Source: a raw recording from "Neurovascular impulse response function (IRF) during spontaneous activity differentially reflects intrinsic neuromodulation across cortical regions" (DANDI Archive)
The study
The authors image the dorsal cortex of awake, head-fixed mice through a wide-field microscope during spontaneous activity, and ask whether the coupling between neuronal activity and blood vessels depends on neuromodulation and arousal, and differs between cortical regions.

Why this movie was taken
It is one of many resting recordings, not chosen for what it shows; no stimulus. Male Thy1-jRGECO1a mouse, P111, with GRAB-NE. One hemisphere, front up, midline at left; single cells not resolved. Panels, left to right: neuronal calcium (jRGECO1a), norepinephrine (GRAB-NE), total hemoglobin change (blood volume), deoxyhemoglobin change; brighter means more. Vessel outlines or dimming in panels 1-2 can be artefacts, as can ruler-straight lines. Clip 0-37.4 s, 188 frames, about 0.2 s apart, each averaging two of the original 10 Hz frames. Processed change-from-baseline data, lightly smoothed, fixed grey range per panel; no motion or bleaching correction by the clip makers; scale not recorded. Pupil (fraction of eye diameter; run median 0.40) is 0.28-0.34, except 0.39 at 13.5-15 s; whisking averages stay at 0.05-0.13 of a run maximum of 1.00.

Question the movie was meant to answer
How do calcium, norepinephrine and the two hemoglobin signals vary over time and across the cortex during spontaneous activity, and how do they relate to each other and to pupil size?

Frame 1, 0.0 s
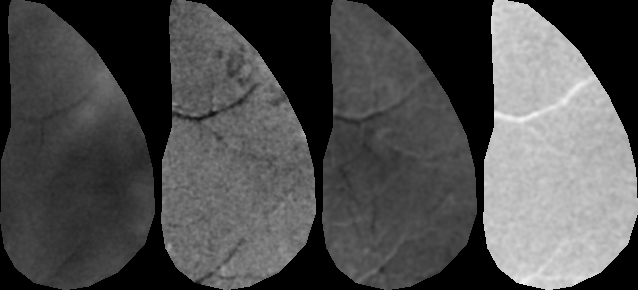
The dorsal cortex of an awake, resting mouse is a sheet of neurons fed by surface arteries that dive inward and drained by surface veins. Here jRGECO1a reports pooled calcium in Thy1-expressing neurons, mostly pyramidal cells, while GRAB-NE reports norepinephrine, which reaches cortex from locus coeruleus axons. From other work, active neurons dilate arterioles within about a second or two, so blood volume rises and the extra oxygenated flow washes out deoxyhemoglobin; norepinephrine can oppose this by constricting vessels. With no stimulus, the recording asks how these signals covary, by region and with arousal.

The cortex starts quiet, with its blood supply close to the run's baseline. Neuronal calcium is low across most of the hemisphere, lowest in the centrolateral part, with only weak activity in an anterolateral patch and along the posterolateral edge. GRAB-NE is about 1.3% below baseline and nearly uniform, without regional structure. Total hemoglobin is about 1 µM and tissue deoxyhemoglobin about 0.4 µM above baseline, small changes that do not show poor perfusion; the bright deoxyhemoglobin panel mainly reflects its display range. The large vessel crossing the anterior cortex holds more deoxyhemoglobin than tissue, so it is probably a vein. Its dark outline in the GRAB-NE panel is probably hemoglobin absorption. The pupil, below its run median, and little whisking indicate low arousal.

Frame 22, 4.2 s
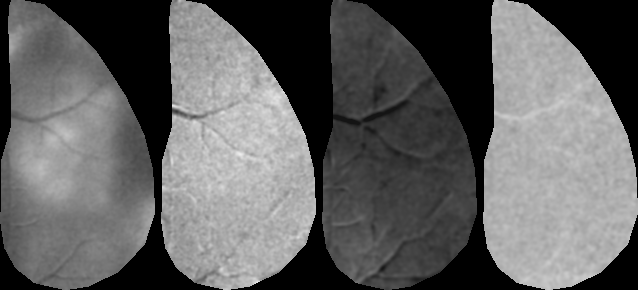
The cortex moves from brief regional activity into a broad burst, after a first small burst has already been answered by the blood supply. A lateral strip of neurons, then at 1.4-1.6 s posterior and medial cortex, then a lateral patch each become active and fade within about a second. After a low point near 3.0 s, calcium climbs first in posteromedial cortex, then steeply across medial and central areas, probably including somatosensory cortex, while a lateral band stays quieter. Recurrent and long-range excitation probably recruits these areas together.

After the 1.6 s activity, total hemoglobin rises by about 1.6 µM, peaking at 2.4 s with posterior vessels filling, and deoxyhemoglobin falls by over 2 µM by 2.6 s, as expected of a brief dilation; both reverse by 3.6 s. Little extra blood has arrived yet for the new burst, in line with the vascular delay. The large anterior vessel swings smoothly above and below tissue in deoxyhemoglobin, following tissue within about 0.4 s, which fits a vein draining that tissue, although paired edges at 3.6-4.2 s also suggest some movement.

GRAB-NE brightens almost uniformly by about 1.5% between 3.0 and 4.0 s, as expected of widely branching locus coeruleus axons. Falling hemoglobin absorption could contribute, and the pupil stays small, so this is at most a modest arousal shift.

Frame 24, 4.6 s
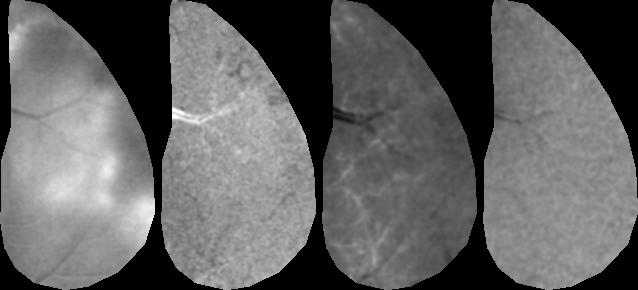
The burst strengthens and spreads laterally rather than filling the cortex evenly. Calcium, first strongest in medial and central areas, builds by 4.4 s along a sharp lateral border. By 4.6 s it peaks there in discrete patches, probably lateral somatosensory cortex, and at the posterolateral edge, while an anteromedial strip also brightens. The adjoining lateral band and much of frontal cortex stay quieter, so recruitment probably follows areal connections rather than simple spread to neighbours.

GRAB-NE stays high at 4.4 s, then drops across the hemisphere within 0.2 s. That is probably too fast for norepinephrine clearance and sensor unbinding, so the earlier rise is weak evidence for release; hemoglobin absorption or movement may contribute.

Total hemoglobin rises, with fine branching vessels standing out medially and posteriorly, while deoxyhemoglobin falls. This is the direction expected when arteries dilate and fresh blood enters, but the abrupt change includes quiet areas, so pulsation or movement remains possible until it persists.

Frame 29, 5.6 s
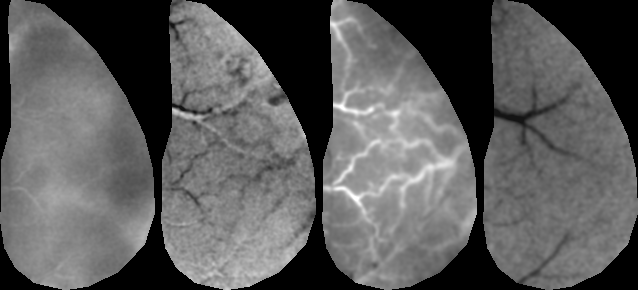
The burst now fades as the cortex's blood supply opens up. Neuronal calcium stays high in central and medial areas, peaks at about 5.2 s, then falls by more than half in central cortex within 0.4 s, with the lateral band lowest, although it remains above its resting level. Such a synchronous fall suggests that recurrent excitation is giving way to inhibition or adaptation.

Total hemoglobin climbs steadily across a winding, interconnected network, probably pial arteries: medial branches stand out first, then the thick lateral trunk. This persistence favours real dilation over the pulsation or movement I considered at 4.6 s. It follows the calcium rise by roughly a second, and probably includes dilation conducted along vessel walls, since arteries over quieter lateral cortex fill too.

The straighter, branching anterior vessel stays low in deoxyhemoglobin from 4.8 s, as expected of a vein receiving better-oxygenated blood; tissue levels still fluctuate.

GRAB-NE rebounds by 4.8 s and falls again at 5.4 s, with dark outlines matching the arteries, so hemoglobin absorption contaminates it and no norepinephrine change is established.

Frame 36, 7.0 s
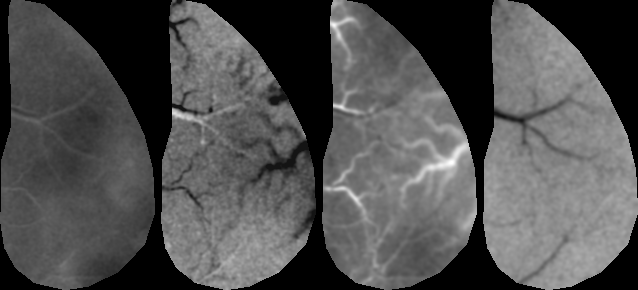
The cortex makes one more, weaker burst, then falls quiet, and its blood supply begins to follow. Calcium revives at 6.0 s, strongest in a posteromedial focus. By 6.4 s it has dropped almost everywhere, and by 7.0 s it is lowest in central cortex, one of the areas that had been active. That suggests neurons there have entered a silent phase, probably through adaptation or inhibition, while a lateral patch becomes slightly active.

Total hemoglobin is greatest around 6.0-6.4 s, about a second after the main calcium peak, then recedes. Central and medial branches fade sooner than the lateral trunk, so arterial tone probably recovers unevenly.

Tissue deoxyhemoglobin rises from about 6.6 s, as expected when inflow wanes, yet the large vein stays low, probably still draining oxygen-rich blood.

GRAB-NE dips and recovers within 0.4 s while artery outlines darken, so norepinephrine release remains unproven.

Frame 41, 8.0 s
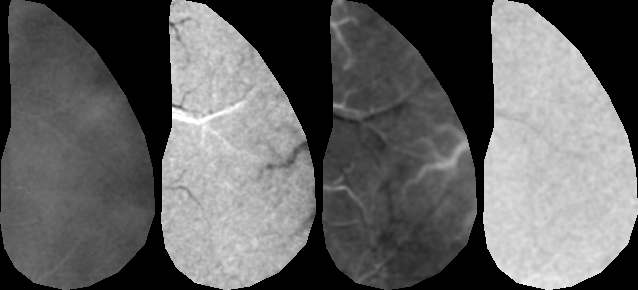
The cortex's blood supply now constricts back toward rest after the burst. Total hemoglobin falls steadily from about 7.2 s: fine and medial branches fade first, while the lateral arterial trunk still holds extra blood at 8.0 s, again suggesting uneven recovery of arterial tone. Deoxyhemoglobin climbs almost everywhere at a steady 0.6 µM or so every 0.2 s, and the large vein loses its contrast with tissue, as expected when slower inflow lets tissue extract more oxygen and that blood reaches the vein. The steadiness argues against a single movement step.

Meanwhile a lateral group of neurons becomes active, is clearest at 7.4-7.6 s, and fades by 7.8 s. By 8.0 s central, medial and anterolateral neurons have left their silent phase together, the start of another broad activation. It is too recent for a vascular response.

GRAB-NE brightens broadly as artery outlines fade. Norepinephrine could be rising and aiding constriction, but less absorption by hemoglobin would look the same, and the pupil stays small.

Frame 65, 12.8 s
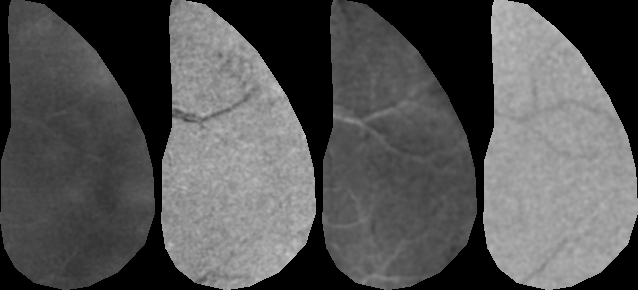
The cortex fires two more broad bursts, and its blood supply answers each within about a second. At 8.0-8.4 s central, anterolateral and posterior neurons fire together, sparing the lateral band. Central neurons then fall quiet from about 9.2 s while lateral and frontal patches flicker. At 11.4 s frontal and lateral neurons fire briefly, and from 11.6 s posterior, central and then anterolateral neurons join a second burst, again sparing the lateral band and fading by 12.8 s.

Total hemoglobin rises by about 1 µM by 8.8 s and 1.5 µM by 12.4 s, and deoxyhemoglobin falls by about 2 µM or more by 9.2 and 12.8 s, so the order of firing, filling and washout repeats. Lateral tissue gains blood ahead of the rest by 12.0 s, after its own brief firing. Deoxyhemoglobin begins to fall as the second burst begins, early for dilation, so other influences may add. Between bursts blood volume sinks and deoxyhemoglobin climbs, also in the anterior vein, as inflow wanes; the lateral arterial trunk loses its extra blood by 10.4 s.

GRAB-NE falls as blood volume peaks after each burst, as absorption predicts, and vessel contrast flips near 12 s suggest movement; the pupil stays small.

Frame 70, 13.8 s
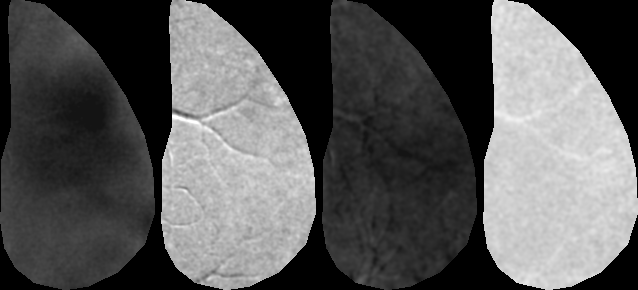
The cortex's blood volume now falls after the burst, as the neurons that drove it fall silent. Calcium has been declining since about 12.2 s; total hemoglobin follows, dropping from about 1.4 µM at 12.8 s to slightly below baseline by 13.4 s, as expected when dilation ends and tone overshoots a little. Deoxyhemoglobin lags, rising steadily from 13.0 s by about 2 µM by 13.8 s, fitting continued oxygen extraction from slower inflow. The loss is spread through the tissue, with no clear narrowing of the winding arterial trunk. The sharpest dark line, in a branch of the anterior vein, lies beside a bright edge and suggests movement.

A lateral patch of neurons fires weakly at 13.0-13.4 s, then anterolateral and central neurons fall deeply silent by 13.8 s, probably through adaptation or inhibition.

GRAB-NE brightens from 13.2 s in fluctuating steps as blood volume falls, and the pupil average covering 13.5-15 s widens to 0.39. A brief arousal shift with norepinephrine release is possible, but GRAB-NE was as bright at 10-12 s with a small pupil, and reduced absorption would itself brighten it. Blood volume falls before the recorded widening, so adrenergic constriction is not needed to explain it.

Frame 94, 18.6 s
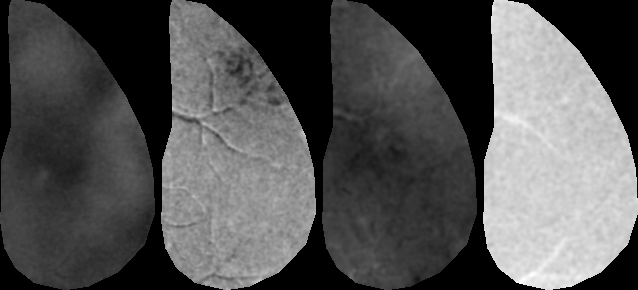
Cortical neurons break their silence with another broad burst, and their blood supply responds modestly. Calcium is low almost everywhere at 14.6 s. From 15.2 s posterior and medial neurons, then by 15.4 s central and anterolateral ones, are active together, sparing the lateral band again. Activity then shrinks to an anterolateral focus, flares there and in frontal cortex at 17.4 s, and by 18.6 s the pattern has partly reversed: frontal and lateral neurons are modestly active while central neurons are silent, perhaps through adaptation.

Total hemoglobin rises by about 1 µM by 16.0-16.4 s and deoxyhemoglobin falls by about 2 µM by 16.6 s, similar to the response after the comparable 8.2 s burst, so coupling persists after the pupil widening. The gain is mainly in frontal and posterior tissue; the lateral arterial trunk does not refill, and a forked posterior vessel, probably an artery, narrows at 15.6-16.2 s before recovering by 16.8 s. Tone therefore differs between vessels. By 17.8 s blood volume is back near baseline and deoxyhemoglobin is up again.

GRAB-NE fluctuates around a modest high until 15.6 s and falls as blood volume rises. It brightens again by 17.8 s with a small pupil and low blood volume, so hemoglobin absorption weakens a norepinephrine explanation.

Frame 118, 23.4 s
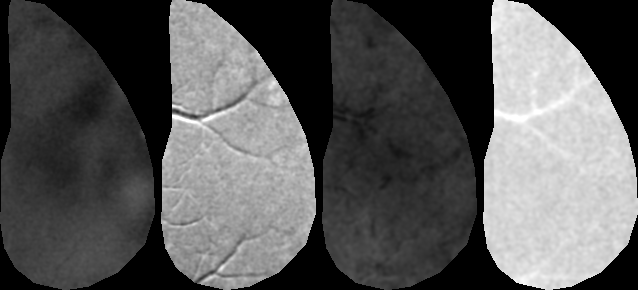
Cortical activity passes between regions and then spreads as another broad burst, with blood following each. At 19.0-19.6 s lateral neurons, probably somatosensory, fire strongly with a weaker frontal group. They stop abruptly by 19.8 s, and from 20.0 s posterior neurons lead a burst that takes in central cortex by 20.4 s and peaks in anterolateral cortex at 20.8 s, sparing the lateral band. The lateral and frontal groups revive weakly at 22.4 s before most of the cortex quietens. Long-range connections probably favour one network over another.

After the lateral firing, lateral tissue gains about 1 µM of blood relative to the rest of the hemisphere, peaking near 20.0 s, a clear local response. After the broad burst, total hemoglobin rises by about 1.7 µM by 21.2 s, most in posterior cortex where firing began, and deoxyhemoglobin falls by about 2 µM by 21.4 s, which fits brief dilation and washout. By 22.6 s blood volume is back to baseline and deoxyhemoglobin is rising again.

GRAB-NE jumps as the burst begins, is lowest at 21.0-21.6 s when blood volume is high, and brightens as blood recedes, with the pupil still small. Paired vessel edges at 23.4 s suggest movement, so absorption and movement remain likelier explanations than norepinephrine release.

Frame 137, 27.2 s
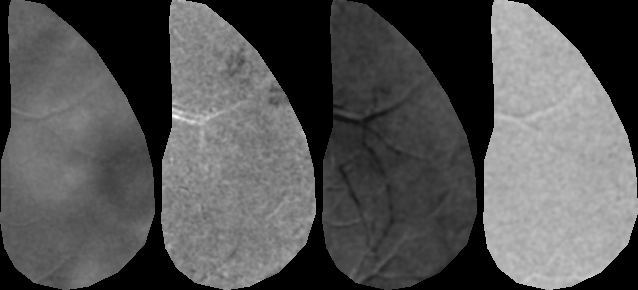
Cortical neurons drop into a deep pause and then rebound into a broad burst. Posterior neurons fire weakly at 24.0-24.4 s, and lateral and frontal activity fades by 25.2 s. By 26.0 s anterolateral neurons are profoundly silent, with a quieter zone running into central cortex. Posteromedial neurons start the burst at 26.2 s, anterolateral and central ones fire most strongly at 26.6 s, and by 27.2 s activity is strongest in medial, central and anterolateral cortex, sparing the lateral band again. Neurons recovering from shared inhibition or adaptation probably become excitable together, as in the slow up-and-down states of other low-arousal recordings.

The vessels follow even weak activity. Posterior tissue and vessels gain blood by 25.0-25.8 s, about a second after the posterior firing, while deoxyhemoglobin falls across the hemisphere; that inflow precedes the burst and cannot be a response to it. After burst onset deoxyhemoglobin falls again, from 26.4 to 27.2 s, and blood volume starts to rise. The forked posterior artery narrows by 27.2 s, as it did near 16 s, so its tone may be oscillating.

GRAB-NE brightens by 26.0 s, before the burst, and falls by 27.2 s, but the anterior vessel's contrast flips and the pupil stays small, so norepinephrine release remains unproven.

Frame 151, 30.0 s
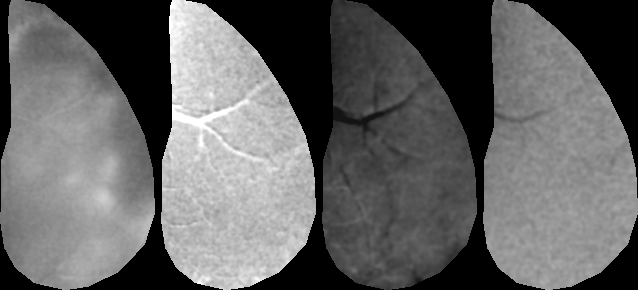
Cortical neurons finish one burst, fall silent, then fire a stronger one, while blood reaches the arteries in the pause between. The burst strengthens and peaks at 27.4-27.8 s, first in medial and central cortex, then also in posterior and posterolateral cortex and along the lateral band's border. It fades by 28.2 s and calcium is low almost everywhere by 28.8 s. The medial artery and the forked posterior artery, still narrowed at 27.6 s, fill by 28.8 s. This is about two seconds after the burst began and one after its peak, so it supports delayed dilation. By 29.6 s they have lost most of that extra blood.

The new burst begins at 29.2 s and is strongest in discrete patches along the lateral band's border, as at 4.6 s, suggesting that recovered excitability re-engages the same network.

GRAB-NE rises steeply across the hemisphere with this burst. Release is possible, but the pupil stays small and the anterior vein brightens as its total hemoglobin falls, so reduced absorption contributes. The vein changes along its length rather than as paired edges, so it may really be losing blood, though a focus shift could mimic this. Deoxyhemoglobin, despite fluctuating, is lower at 30.0 s than at 28.2 s, fitting better-oxygenated inflow.

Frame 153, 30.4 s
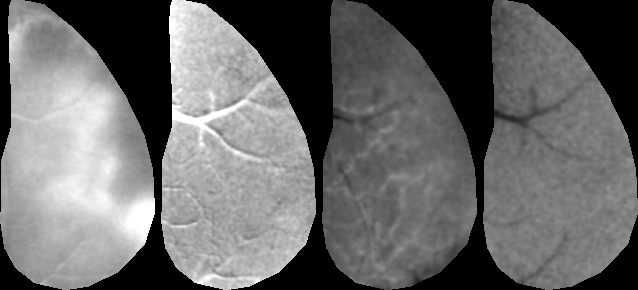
The new burst now recruits most of the central cortex, and the arteries begin to fill with it. From the patches along the lateral border, neuronal calcium rises across central, medial and anterolateral areas within 0.4 s. A posterolateral focus, probably auditory or temporal association cortex, becomes the most active, while the lateral band and a frontal area stay quieter. Such rapid joint recruitment of separate areas fits strong recurrent and long-range excitation.

Total hemoglobin rises, and by 30.4 s the winding central and lateral arteries stand out against tissue. This is early for a response to the burst's strongest phase, but could be dilation begun by its onset. Deoxyhemoglobin falls modestly, and the anterior vein and posterior branches darken, as expected of better-oxygenated blood.

GRAB-NE drops across the hemisphere by 30.2 s and partly rebounds by 30.4 s, probably too fast for norepinephrine clearance. The vein's contrast vanishes and returns with it, and vessels show paired edges, so movement or focus shift now better explains the venous blood loss I considered at 30.0 s.

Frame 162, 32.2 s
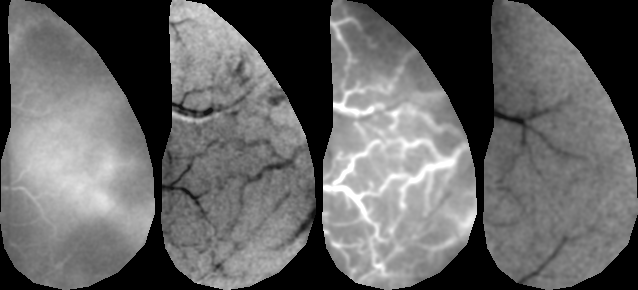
The burst peaks and begins to collapse while the cortex's arteries keep opening. Activity moves from the lateral border and posterolateral focus into medial and central neurons, which peak at about 31.6 s and fade by 32.2 s; posterior neurons quieten by 32.0 s.

The winding arteries fill steadily, first as thin lines and then as thick trunks entering from the medial and lateral edges, probably anterior and middle cerebral branches. Tissue gains blood too. This sustained filling strongly supports real dilation, building for about two seconds from its start about a second after burst onset, and outlasting peak firing. Arteries over quieter lateral and frontal cortex also fill, as expected if dilation is conducted along vessel walls.

Tissue deoxyhemoglobin stays low, and so does the anterior vein, fitting washout by oxygen-rich blood. Its total hemoglobin also stays low through 31.2 s, so movement alone, which I favoured at 30.4 s, is less convincing.

GRAB-NE stays high until 31.2 s, although blood volume is already rising, then falls as dark outlines appear over the filling arteries. Hemoglobin absorption probably explains much of the fall, but not the preceding high, so some norepinephrine release with the burst, or leakage of the calcium signal, remains possible.

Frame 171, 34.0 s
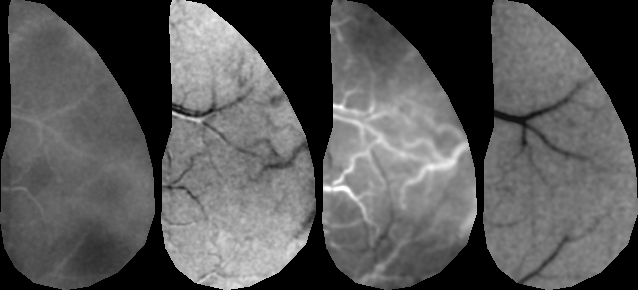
The burst I called collapsing at 32.2 s revives before neurons fall quiet. Calcium dips at 32.4 s, then strengthens in medial and central cortex and patches along the lateral border by 33.2 s. It extends forward into anterolateral cortex at 33.4 s and is far lower almost everywhere by 34.0 s, suggesting that excitation rebounds once before adaptation or inhibition wins.

Arteries stay wide until about 33.2 s, then lose blood, with frontal and posterior tissue draining before the medial and lateral trunks. Tissue deoxyhemoglobin drops at 32.6-33.2 s, about three and a half seconds after burst onset, which fits washout, although the abrupt step could include movement. It recovers by 33.6 s, yet the anterior vein and a posterior one stay low while their total hemoglobin rises, as expected if oxygen-rich blood reaches veins late.

GRAB-NE is lowest at 32.8 s, when artery outlines are darkest, and brightens as blood recedes. Hemoglobin absorption therefore explains it better than norepinephrine release; paired edges on the anterior vein also suggest movement.

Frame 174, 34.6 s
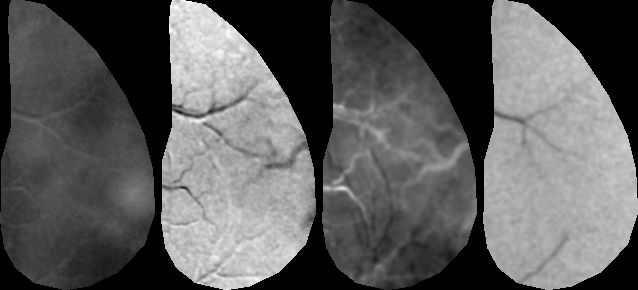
The cortex's arteries now constrict back toward rest, and tissue oxygenation falls with them. Total hemoglobin drops steadily across the hemisphere from 34.0 s; frontal and posterior tissue becomes poorest in blood, while the medial and lateral trunks dim but still hold extra blood. Deoxyhemoglobin climbs almost uniformly over the same 0.6 s, as expected when slower inflow lets tissue extract more oxygen. The anterior and posterior veins rise too but stay below tissue, so oxygen-rich blood is probably still draining. This sequence resembles the recovery after the 5 s burst. The steady change makes a single movement step unlikely, although the speed is striking for tissue oxygen alone.

A lateral group of neurons, probably somatosensory, fires from 34.2 s and persists, while a weaker central activation at 34.4 s fades and anterolateral neurons fall silent. The lateral activity is too recent to have driven dilation.

GRAB-NE brightens broadly, but falling hemoglobin absorption could produce this, and the pupil stays small, so norepinephrine-driven constriction remains unproven.

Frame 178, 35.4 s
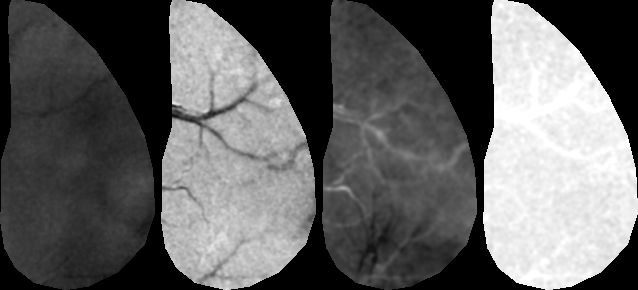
The cortex's veins now carry deoxygenated blood as inflow keeps falling after the burst. Deoxyhemoglobin climbs across the whole hemisphere to about 2.6 µM above baseline, and the anterior vein crosses from below tissue to above it at about 35.0 s, its frontal branches first but trunk and posterior branch within 0.2-0.4 s. The oxygen-rich outflow I described at 34.6 s has therefore ended. The crossing is too nearly simultaneous to show blood draining downstream. The vein reaches the display ceiling, hiding its true peak, while tissue levels off just below it.

The medial and lateral arterial trunks dim but keep some extra blood, consistent with continuing constriction. Lateral neurons fade and a weak central patch comes and goes, leaving calcium low by 35.4 s. Lateral tissue loses blood more slowly than the rest of the hemisphere from 35.0 s, about a second after the lateral firing, so a small local response is possible beneath the general decline.

GRAB-NE stays high, with only frame-to-frame fluctuation, although rising deoxyhemoglobin should dim it. Its darker vein outlines suggest such absorption, so the sustained tissue signal is not explained by hemoglobin alone; a norepinephrine rise is possible but unproven while the pupil stays small.

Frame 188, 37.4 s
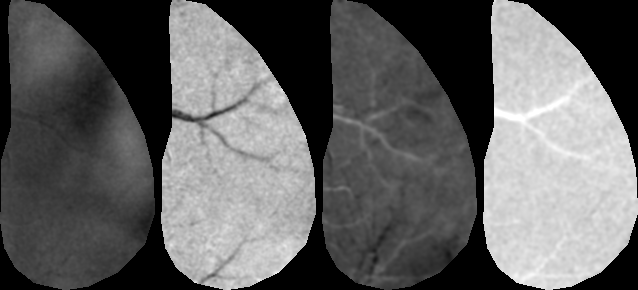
The cortex settles back toward its resting blood volume while its neurons divide into active and silent regions. From about 36.0 s frontal neurons gradually become active and lateral ones flicker; by 37.4 s both are moderately active, while anterolateral neurons between them fall deeply silent. Frontal and lateral neurons also fired together near 19 s, so this is probably a recurring network, with the silent region inhibited or in a down state.

The medial and lateral arterial trunks lose most of their remaining extra blood, completing the uneven return of arterial tone, and total hemoglobin ends less than about 1 µM above baseline. The dark posterior vessels only partly recover. The anterior vein keeps high deoxyhemoglobin, supporting real venous deoxygenation. Tissue deoxyhemoglobin eases from 2.6 to about 1.7 µM by 35.8 s and then stays raised, no faster than it climbed, so slow return toward balanced flow and extraction is a sufficient explanation.

GRAB-NE stays high and nearly uniform while the medial artery's outline fades with its blood, which shows absorption at vessels. Its tissue level is higher than at similar blood volume early in the clip, so absorption does not explain all of it; slow norepinephrine change or sensor drift is possible. With the pupil small and no regional GRAB-NE pattern, nothing links norepinephrine to the new neuronal activity.

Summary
The cortex couples firing neurons to the arteries that feed them: activity can dilate arterioles, add blood and wash out deoxyhemoglobin. At rest, this hemisphere alternated between broad bursts, regional activity and silence. Calcium rose across medial and central areas from about 4 s and peaked near 5.2 s; winding pial arteries filled about a second later, peaked at 6.0-6.4 s, and lost their extra blood by 10.4 s. Smaller bursts near 1.6, 8.2, 12.0, 15.4, 20.6 and 27.6 s were each followed within about a second by roughly 1-1.7 µM more hemoglobin and 2 µM or more less deoxyhemoglobin, including the 15.4 s burst, which followed the clip's only clear pupil widening (13.5-15 s). The longest burst, from 29.2 s to about 33.6 s, filled the arterial network, with wide trunks from 32 s. Arteries then probably constricted, and the anterior vein, low in deoxyhemoglobin during filling, became deoxygenated by 35.2 s. By 37.4 s blood volume was near its resting level, with frontal and lateral neurons moderately active.

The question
Partly. Calcium was regional and fast, while hemoglobin changed more slowly and broadly. Calcium led total hemoglobin by about 1.0 s over the clip (correlation 0.85) and by about 0.6 s between the large bursts (0.63 at 13-26 s), and deoxyhemoglobin ran opposite to blood volume. Coupling was also local: lateral tissue filled after lateral firing at 19.0-19.6 s, and posterior tissue after posterior firing at 20.0-20.8 and 24.0-24.4 s. Whether its strength differs between regions remains unresolved. GRAB-NE was nearly uniform and fell when arteries filled (5.4-7.0, 21.0-21.6, 31.4-33.2 s), but total and deoxyhemoglobin together explain only about 30% of its smoothed variation. It also brightened as large bursts began (3.8-4.4, 29.6-31.2 s) and ended high, so release, calcium-signal leakage, imperfect correction and drift all remain possible. It was no brighter during the pupil widening than at 10-12 s with a small pupil; one such event cannot establish a relation to arousal.

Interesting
1. Broad bursts spared a lateral band, whereas lateral and frontal neurons fired together at 19.4 and 37.4 s. This could be two competing networks. Moderately sure of the pattern, unsure of competition. Test: map seed correlations across runs onto an atlas, then silence one network optogenetically.

2. Arteries over quieter lateral and frontal cortex also filled (5.6, 32.2 s). Dilation may travel along endothelium, as stimulus-evoked dilation travels upstream along pial arteries in awake mice (PMC7481125), although upstream trunks serving active tissue would look similar. Moderately sure of the filling, less of the mechanism. Test: two-photon diameter measurements along one artery, with endothelial Kir2.1 deleted.

3. Anterolateral neurons were profoundly silent at 26.0 s, then among the most active at 26.6 s; broad silence also preceded the 15.4 s burst. Silence may leave neurons synchronously excitable, as in down-to-up transitions. However, the largest burst (29.2 s) followed only shallow silence, so depth does not set burst size here. Fairly unsure, with so few events. Test: compare silence depth with the next burst across runs, with electrode recordings to exclude hemoglobin effects on calcium.

